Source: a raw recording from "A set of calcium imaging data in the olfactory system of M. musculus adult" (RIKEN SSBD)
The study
In vivo two-photon GCaMP imaging of sensory neuron cell bodies, their axon terminals in olfactory bulb glomeruli, and mitral/tufted cells, comparing activity during nasal airflow and during odors at several dilutions.

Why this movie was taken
It is one of many recordings in that collection, not chosen for what it shows. A living, tracheotomized adult mouse gets artificial sniffing (one cycle per 0.6 s, inferred) and 'Hex' 1:100 (hexanoic acid or hexanal; name and dilution inferred from the file label) for 12 s. GCaMP3 is in mitral/tufted cells; that these are dendrites in glomeruli is inferred. No stimulus trace exists; onset near 55 s is inferred from signal timing in sampled trials of this series, so the end would be near 67 s. Both panels show the same 342 x 24 µm strip, 0.66 µm per pixel. Top: fluorescence, lightly smoothed. Bottom: dF/F against the 48-53 s mean, blurred 4 µm: black no change, red to yellow to white increases, blue to cyan decreases. Frames are 0.1 s apart, each the mean of 3 scans, covering 48.0-75.9 s of an 81 s recording. Motion and bleaching are uncorrected, and detector offset is not subtracted.

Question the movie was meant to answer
Does the calcium signal change around the odor period, and if so where, when and in which direction?

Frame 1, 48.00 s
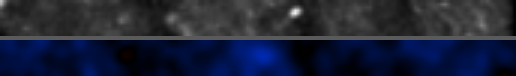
Mitral and tufted cells carry the olfactory bulb's output. Each typically sends one apical dendrite into a single glomerulus, where its tuft receives glutamate from sensory axons that share one odorant receptor, while periglomerular and short-axon cells adjust that input and inhibit neighbouring glomeruli. GCaMP3 reports calcium entering these dendrites with synaptic drive and spikes, so a rise suggests excitation, and a fall below a tonically active baseline suggests inhibition or lost drive. Airflow alone can also drive the circuit, because sensory neurons in other work respond to mechanical stimulation as well as to odor.

Here the labelled neuropil forms broad, textured patches separated by dimmer gaps. One patch is roughly 80 µm across, a plausible size for a glomerulus, and the compact bright spot at its edge may be a thick dendrite or a small cell body.

The cells are in their pre-odor state, about 7 s before the inferred onset. Calcium sits slightly below its 48–53 s mean across most patches, most clearly in the patch beside the bright spot. This could be the low phase of a sniff-locked rhythm, but one 0.1 s frame cannot separate that from noise, slow drift or tissue movement. The coming odor tests whether individual glomeruli depart from this baseline.

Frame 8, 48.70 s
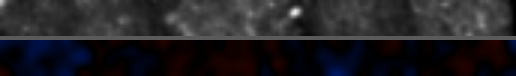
The mitral and tufted cell dendrites are still in their pre-odor state, fluctuating weakly around their mean with no lasting change. Calcium signal in the central patches rose from its initial low to slightly above the mean at about 48.2 s, was low again by 48.5–48.6 s, and is now back near the mean. The patch at the far end, away from the central ones, did not join that rise.

The spacing would fit one 0.6 s artificial sniff, with airflow briefly driving sensory axons and so the dendrites; in other work sensory axons in about half of glomeruli respond to airflow (PMC13116878). From a single cycle that is only a guess. The fall over 0.2–0.3 s does not count against calcium, because GCaMP3 signals in beating heart cells decay over roughly 0.2 s (PMC4630588). The changes cross dim gaps as well as patches, though, so tissue movement and noise remain alternatives. The early dip beside the bright spot did not persist, so it gives no evidence of sustained inhibition there.

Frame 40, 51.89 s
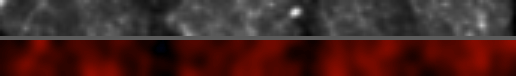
Before the inferred odor onset, the mitral and tufted dendrites already follow a rhythm, probably set by the artificial sniff. Calcium in the central patch rises and falls by roughly 20–25% every 0.6 s, most strongly beside the bright spot. The first patch and the one beyond the bright spot follow more weakly and slightly later, and the end patch hardly at all. The bright spot itself barely takes part and the tissue does not slide in step, so calcium explains the rhythm better than movement. Airflow alone probably drives it: in other work about half of glomeruli respond to airflow, each by its own amount (PMC13116878).

The end patch instead showed a slower rise of its own from about 50.2 to 51.3 s, reaching some 20% at 50.7 s. That rise stopped at the patch's anatomical border, which fits one glomerulus whose dendrites share a private sensory input and excite one another.

The rise at 51.9 s in all the patches falls on a peak of the rhythm, but it is unusually strong beyond the bright spot and includes the end patch. A bulb-wide excitability shift could add to it, as could a small focus shift, since thin processes sharpened in the first patch. None of this can be credited to odor.

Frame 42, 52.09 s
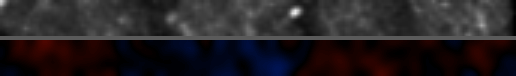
The shared rise in the mitral and tufted dendrites did not last because it was one cycle of the 0.6 s rhythm, now in its falling phase. Within 0.2 s the signal in the patch between the dark gap and the bright spot fell from above its mean to slightly below it. The first patch, whose cycle runs slightly behind, and the patch beyond the bright spot also dropped but remain weakly above their means; the end patch is close to baseline.

The fall keeps the timing of every earlier cycle, so the end of one sniff's airflow drive explains it better than a chance focus shift. Its speed is within reach of GCaMP3, which decays over roughly 0.2 s in beating heart cells (PMC4630588). The thin process in the first patch has blurred again, so slight movement may add to it. The patches differ in the strength and timing of their cycles, which would fit receptors that differ in mechanical sensitivity. A trough this small is not evidence of inhibition. Odor is still about 3 s away by the inferred timing.

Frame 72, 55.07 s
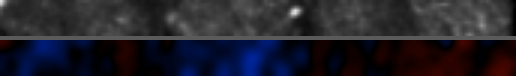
The mitral and tufted dendrites keep cycling with the airflow rhythm right up to the inferred odor onset. In the central patch calcium peaked at about 52.4, 53.0, 53.6, 54.2 and 54.8 s, one peak every 0.6 s, and fell to 5–15% below its mean between most of them. The highest peak, about 20% at 53.6 s, stands out little from the next one, so no burst separate from the sniffs is needed to explain it. The swing is again strongest beside the bright spot, which itself barely changes, and much weaker in the first patch and in the patch beyond, so the central glomerulus's dendrites are probably the most sensitive to airflow here. Matching brightness changes in its thin processes fit calcium, with slight movement possible.

Now, near the inferred onset, the first and central patches are in the trough of their cycle and the end patch is weakly above its mean. The central fall is therefore rhythmic, and neither inhibition nor an odor response can be claimed yet.

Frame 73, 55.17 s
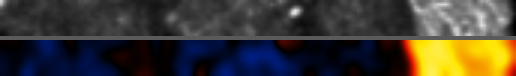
The mitral and tufted dendrites of the end glomerulus have switched on a strong, synchronous calcium response, the first event far larger than the pre-odor rhythm. From near baseline at 55.07 s, the whole patch more than doubled its signal within 0.1 s. Its existing processes brightened in place and the rise stopped at the border that confined the rise near 50.7 s, supporting a single glomerular unit and making a focus shift unlikely.

Its timing fits odor arrival, although the onset was itself inferred from such signals. Probably the parent sensory axons released glutamate together as a sniff carried odor to their receptors. In other work, external tufted cells and excitation between dendrites amplify such input into a burst shared across the glomerulus, which would explain this abrupt, patch-wide start.

A thin diagonal process crossing the central patch brightens at the same moment, from about 5% to almost 20% above its surroundings, more than in any earlier frame. It may be a dendrite of a cell driven by the same input as the end glomerulus, passing through territory that does not respond. The neuropil of the other patches stays near or weakly below its mean, as expected in the trough of its rhythm, and shows neither excitation nor clear lateral inhibition so far.

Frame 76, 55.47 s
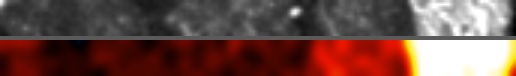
A second group of mitral and tufted dendrites, in the patch between the bright spot and the end glomerulus, is now joining the response, later and more weakly. Its calcium was near baseline until 55.27 s, then climbed at 55.37 and 55.47 s beyond its earlier flicker, while the end glomerulus kept rising past the top of the display scale. The selectivity I described at 55.17 s therefore held only for the first moments.

The new rise fills its patch, stops near the gap by the bright spot and does not fade with distance from the end glomerulus. With its 0.1–0.2 s lag, that argues against scattered light alone. This is probably another glomerulus whose receptor binds the odor less well, so its sensory axons drive the dendrites more slowly. A thin process there also sharpened, so a focus shift may contribute.

The first and central patches moved from slightly low to weakly positive, still within pre-odor fluctuations. No inhibition is visible.

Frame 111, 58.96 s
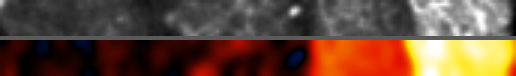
The two responding glomeruli have moved from onset into sustained activity that pulses with every sniff. Calcium in the end glomerulus's mitral and tufted dendrites peaks every 0.6 s, near 290–300% above baseline for the first two sniffs and 205–235% afterwards, and falls between sniffs without ever returning to baseline. Probably each sniff renews odor-driven release, and the indicator has too little time to decay fully. The drop after the first two sniffs suggests receptor adaptation, transmitter depletion or periglomerular inhibition of axon terminals and dendrites.

The neighbouring glomerulus pulses too, about 0.15–0.2 s behind, and strengthened after about 57.7 s. Slowly growing drive, calcium summing over sniffs or relief from inhibition could explain the climb; rises in glutamate that build up over sniffs are known in other work, including for hexanoic acid (PMC8059884). A sub-micrometre tissue shift began at about the same time and may exaggerate it.

The first and central patches keep their airflow rhythm, but its average now sits some 10–20% above the pre-odor level. The central patch's thin diagonal process stays raised well beyond its surroundings, so it is probably an active dendrite. The small dip beside the bright spot comes mainly from displacement of that compact structure, not inhibition.

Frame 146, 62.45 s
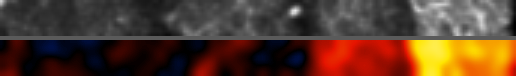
The end glomerulus is slowly losing calcium while the odor, by the inferred timing, should still be present. Its mitral and tufted dendrites still answer every sniff with a swing of about 80% peak to trough, but averaged over a sniff their calcium fell from about 165% above baseline at 59–60 s to near 125% now, and both the peaks and the troughs between them are lower. Its processes stay in place and the weakly responding patches show no comparable loss, so a focus shift or bleaching is unlikely to explain most of this. Receptor adaptation, transmitter depletion or growing inhibition probably weakens the drive.

The neighbouring glomerulus also pulses, and its average dipped from about 95% at 59 s to 57% near 61 s before partly recovering to about 70% by 62.0 s. The climb I described at 58.96 s was therefore temporary, and its drive seems to vary independently of the end glomerulus's.

The first and central patches keep their rhythm and their small rise above the pre-odor level, and the thin process crossing the central patch stays raised. The bright spot's small dip persists because that compact structure has been displaced, so it does not show inhibition.

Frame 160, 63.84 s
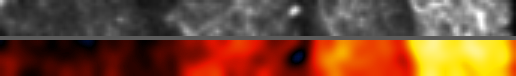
The two responding glomeruli remain strongly active, and the decline I described at 62.45 s in the end glomerulus has levelled off, so it was not a steady run-down of sensory drive. Its mitral and tufted dendrites peak near 160% at 62.54, 63.14 and 63.84 s and dip to about 75–80% at 62.94 and 63.54 s.

This is the same 0.6 s sniff rhythm seen since odor onset, so renewed odor input each cycle is probably pumping calcium on top of a lasting rise. Movement is a poor explanation for most of it: the neighbouring glomerulus peaks about 0.2 s after the end glomerulus, when the latter is already falling, so the patches are not dimming together. The lag probably reflects slower or later drive through a different receptor.

The neighbouring glomerulus has strengthened again, more on its side near the bright spot. The central patch is at the highest peak of its own rhythm so far, about 45% at 63.84 s, but it fell back almost to its pre-odor level between peaks, so a lasting recruitment is unproven. The bright spot's small dip persists through displacement; no glomerulus shows sustained suppression.

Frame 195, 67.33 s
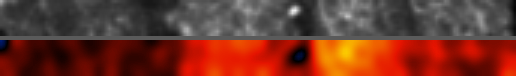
The end glomerulus has stopped answering the sniffs around the inferred end of odor. Its mitral and tufted dendrites peaked near 150–170% every 0.6 s until 66.8 s. The next rise, due near 67.4 s, shows no sign of starting; instead calcium has dropped to about 35% by 67.33 s. Probably the odor-driven release from sensory axons has stopped. The signal halves in roughly a quarter of a second, which is ordinary for GCaMP3 (PMC4630588). The thin process crossing the central patch fades with it, as expected if both share a drive.

The neighbouring glomerulus kept pulsing between about 55 and 100%, and is now at its highest peak since 63.5 s. The central patch's neuropil has climbed since about 66.8 s, to near 55% now, above its earlier peaks. Other trials of the same strip show a similar rise in the central patch around odor end, so release from lateral inhibition or an odor-off response is more likely than a chance focus shift, though slow tissue drift continues.

The first patch made one larger swing, about 50% at 64.43 s, and then returned to its usual weak rhythm, showing no lasting recruitment.

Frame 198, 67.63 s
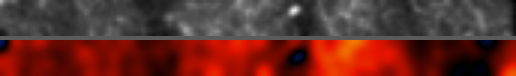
The end glomerulus is completing its switch-off: calcium in its mitral and tufted dendrites keeps falling in each frame from 67.33 s and reaches baseline across most of the patch. Unlike the troughs between sniffs during the odor, this loss is not followed by a new rise. Its processes stay visible in place while the first patch rises, so a focus shift or general dimming is unlikely to explain it. Sensory axons have probably stopped driving these dendrites, leaving calcium to be pumped out and GCaMP3 to unbind. Small areas now dip just below baseline, too weakly to separate post-odor inhibition from noise or drift. The outermost edge remains raised, perhaps from separate processes or edge movement.

The neighbouring glomerulus also declines but stays clearly active. The central patch reached its highest peak yet, almost 70% at 67.43 s, and has fallen back to about 40% by 67.63 s, which is the usual falling phase of its 0.6 s rhythm. That leaves open the release from inhibition or odor-off response I raised at 67.33 s; slower decay or lingering drive could also sustain the neighbouring patch.

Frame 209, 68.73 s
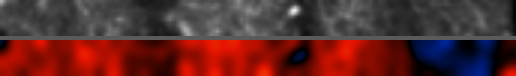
The end glomerulus has gone past switch-off into a post-odor undershoot. Calcium in its mitral and tufted dendrites fell below the pre-odor mean in parts by 67.83 s and across most of the patch from 68.03 s on, about 11% below it now, so the small dips I could not separate from noise at 67.63 s were probably its beginning. The other patches stay above their means and the end glomerulus's processes stay visible in place, which argues against bleaching or dimming of the whole field. Lingering periglomerular inhibition, afterhyperpolarization or depressed sensory terminals could hold calcium below its tonic level; a local tissue shift is less likely but not excluded.

The neighbouring glomerulus stayed strongly active until 68.33 s, then weakened by 68.53 and 68.73 s to about the central patch's level. Longer-lasting odor drive or slower inhibition could explain its persistence.

The central patch keeps its 0.6 s rhythm, with a trough at 68.33 s, on a raised level of about 35%. The first patch has climbed to about 50% at 68.63 s, and its average over a sniff is now the highest of the movie so far. Other trials of the same strip show the first patch rise at this time too, so an odor-off excitation or release from lateral inhibition is more likely than slow drift.

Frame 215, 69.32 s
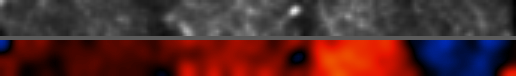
The neighbouring glomerulus is still active after the weakening at 68.73 s: its mitral and tufted dendrites regained calcium by 68.93 s, held it, and rose further across most of the patch at 69.32 s. About 2 s after the inferred odor end, lingering odor, recurrent excitation between dendrites or a post-odor burst could sustain this; without a stimulus trace they cannot be separated. In other work some glomeruli's glutamate input also returns only slowly to baseline after odor (PMC8059884).

The end glomerulus stays below its pre-odor mean in every frame, about 10–15% down, with only its internal pattern flickering and no sniff rhythm. The undershoot has now lasted over a second beside a re-excited neighbour, so it is local and fits persisting inhibition or depressed input better than whole-field dimming.

The first patch fell to near baseline between 68.73 and 69.02 s and stayed there, so its post-odor rise was transient. Its thin process also faded, so focus may contribute. The central patch dimmed at 68.93 s and recovered by 69.2 s, another cycle of its 0.6 s rhythm, still on a raised level.

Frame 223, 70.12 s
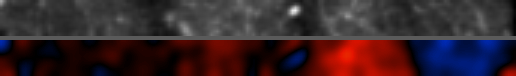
The neighbouring glomerulus is still active about 3 s after the inferred odor end, but the strengthening I described at 69.32 s did not last. Its mitral and tufted dendrites kept that level at 69.42 s, weakened by 69.72 s and partly recovered by 70.02 s. This could be airflow acting on a slowly fading response, since the spacing is near 0.6 s. However, its fine processes change pattern at the low point and return with the recovery, so rhythmic tissue movement probably contributes.

The central patch brightened broadly to about 50% at 69.81 s and fell back to near 10% by 70.12 s. The first patch rose weakly at the same time and also fell. The rise comes one 0.6 s cycle after the last, so it is most simply the airflow rhythm continuing in dendrites that are still more excitable than before odor, rather than a separate burst or a brief focus shift.

The end glomerulus stays below its pre-odor mean through all of this, now for about 2 s and slowly deepening to about 18%, with no trace of the sniff rhythm that dominated it during odor. Its dendrites probably remain inhibited or short of sensory drive.

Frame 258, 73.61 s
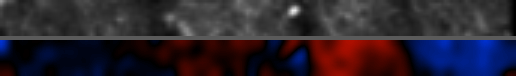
The neighbouring glomerulus is slowly letting go of its calcium, while the end glomerulus stays suppressed. The neighbour's mitral and tufted dendrites fell from about 45–55% above baseline near 70–71 s to below 30% now, with irregular rebounds at 71.1 and 72.4 s. Fading drive, from lingering odor or recurrent excitation, probably underlies the decline, about 6.5 s after the inferred odor end.

The central patch still cycles every 0.6 s, swinging by about 20% as it did before odor, and its average has sunk from about 27% to near 10% above baseline. Its dips and rises, such as those at 71.9 and 72.3 s, are therefore mostly airflow cycles on a fading post-odor rise. The first patch has dropped back to its mean or slightly below.

The end glomerulus has remained below its pre-odor mean for over 5 s. Calcium deepened to about 22% below it by 72 s and has held there without joining the rhythm, so its undershoot still looks local. Prolonged inhibition or depressed sensory terminals could explain it; in other work suppressed mitral and tufted calcium nearly always comes with reduced glutamate input (PMC8059884). Bleaching or slow drift may add a little, since the first patch is slightly low too.

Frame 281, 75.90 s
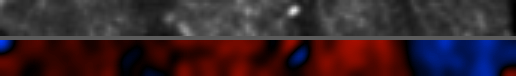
The end glomerulus is still held about 20% below its pre-odor level at the end of the movie, about 9 s after the inferred odor end. Calcium in its mitral and tufted dendrites shows no clear recovery and no sniff rhythm, while the first patch cycles above and below its mean, highest at 74.0 s and low at 74.4 s. That weakens the bleaching or drift I raised at 73.61 s as a cause of the undershoot; lasting inhibition or depressed sensory terminals fit better, though a local tissue shift remains possible.

The neighbouring glomerulus has not finished letting go: it weakened by 75.10 s, rebounded at 75.50 s and remains modestly raised, near 30%. The central patch did the reverse because its own airflow rhythm peaks at other moments, so these swings are not uniform brightness changes.

Overall, the clearest odor-period changes are excitation in two glomeruli, both pulsing with the sniff: one fast and strong and then suppressed, the other weaker, slightly later and outlasting the odor. One thin process crossing the central patch was active with the first. The first and central patches carry an airflow rhythm throughout, with a small rise during odor and a larger, transient one just after it.

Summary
Mitral and tufted cells carry the olfactory bulb's output. Their dendritic tufts, probably the labelled neuropil here, receive glutamate from sensory axons within glomeruli, where local interneurons limit that input. Before odor (48–55 s) calcium already cycled every 0.6 s, the inferred sniff period: by about 25% in the central patch, 12–15% in the first patch and the neighbouring glomerulus, and hardly at all in the end glomerulus. At 55.17 s the end glomerulus's dendrites responded abruptly and together, probably to odor-driven axons, and a thin process crossing the central patch rose with them. They reached almost 300% above baseline for two sniffs, then pulsed with each sniff by about 80% while their average sank from about 190% to 120%. The neighbouring glomerulus joined by 55.37–55.47 s, more weakly and pulsing 0.15–0.2 s later. After a last peak at 66.8 s, the end glomerulus fell to near baseline by 67.63 s and below it from about 68.03 s, reaching about 20% below by 71 s and staying there. The neighbour declined unevenly and was still modestly raised. The first and central patches sat some 10–20% above their pre-odor level during odor and rose further just after it, to averages of about 35–45%, before fading.

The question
Yes, calcium changes around the odor period. It clearly rises in two glomeruli: compare 55.07 with 55.17 s for the end glomerulus, and 55.27 with 55.47 s for its neighbour; both are strong at 62.45 s. The end glomerulus then falls below its pre-odor mean (68.73, 75.90 s), while its neighbour stays raised. Neither glomerulus was clearly suppressed during odor. The first and central patches rise weakly during odor and more at 67–69 s. Three other trials of the same strip repeat these patterns, with the post-odor rise of the first patch weak in one of them, although tissue drift differed between trials; chance or a focus change is therefore unlikely to explain them. Without a stimulus trace or an odor-free trial they cannot prove that odor caused the changes, and using 55 s as evidence is partly circular. Slow tissue drift of under about 1 µm and the unsubtracted offset limit small or quantitative claims; the dip beside the bright spot comes mainly from such drift.

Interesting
1. The end glomerulus stays suppressed for about 8 s while its neighbour remains raised, and it loses all sniff rhythm. This could reflect lasting inhibition or depressed sensory terminals; in other work suppressed mitral and tufted calcium nearly always comes with reduced glutamate input (PMC8059884). I am confident that the drop is local and repeatable, since the other trials show it too, but not of its mechanism. Imaging axon terminals or glutamate and blocking local GABA receptors could test it.

2. The neighbour starts about 0.2 s later, keeps a similar lag in each sniff, responds more weakly and outlasts the end glomerulus. Lower receptor affinity could explain its late, weak start; lingering odor or recurrent excitation could prolong it. I am confident of the difference, not of its cause. A concentration series with an odor sensor, paired with axon imaging, would help.

3. The glomeruli differ in how they follow airflow and odor. The central patch follows the 0.6 s rhythm most strongly without odor, whereas the end glomerulus barely follows it until odor arrives. In other work airflow drives sensory axons in about half of glomeruli, each to its own degree (PMC13116878), so receptor-specific mechanical sensitivity could explain this. The bright spot barely follows the rhythm and the patches peak at different times, so I am fairly confident that it is mostly neural. Recording airflow, varying or stopping it, and blocking sensory input would test this.

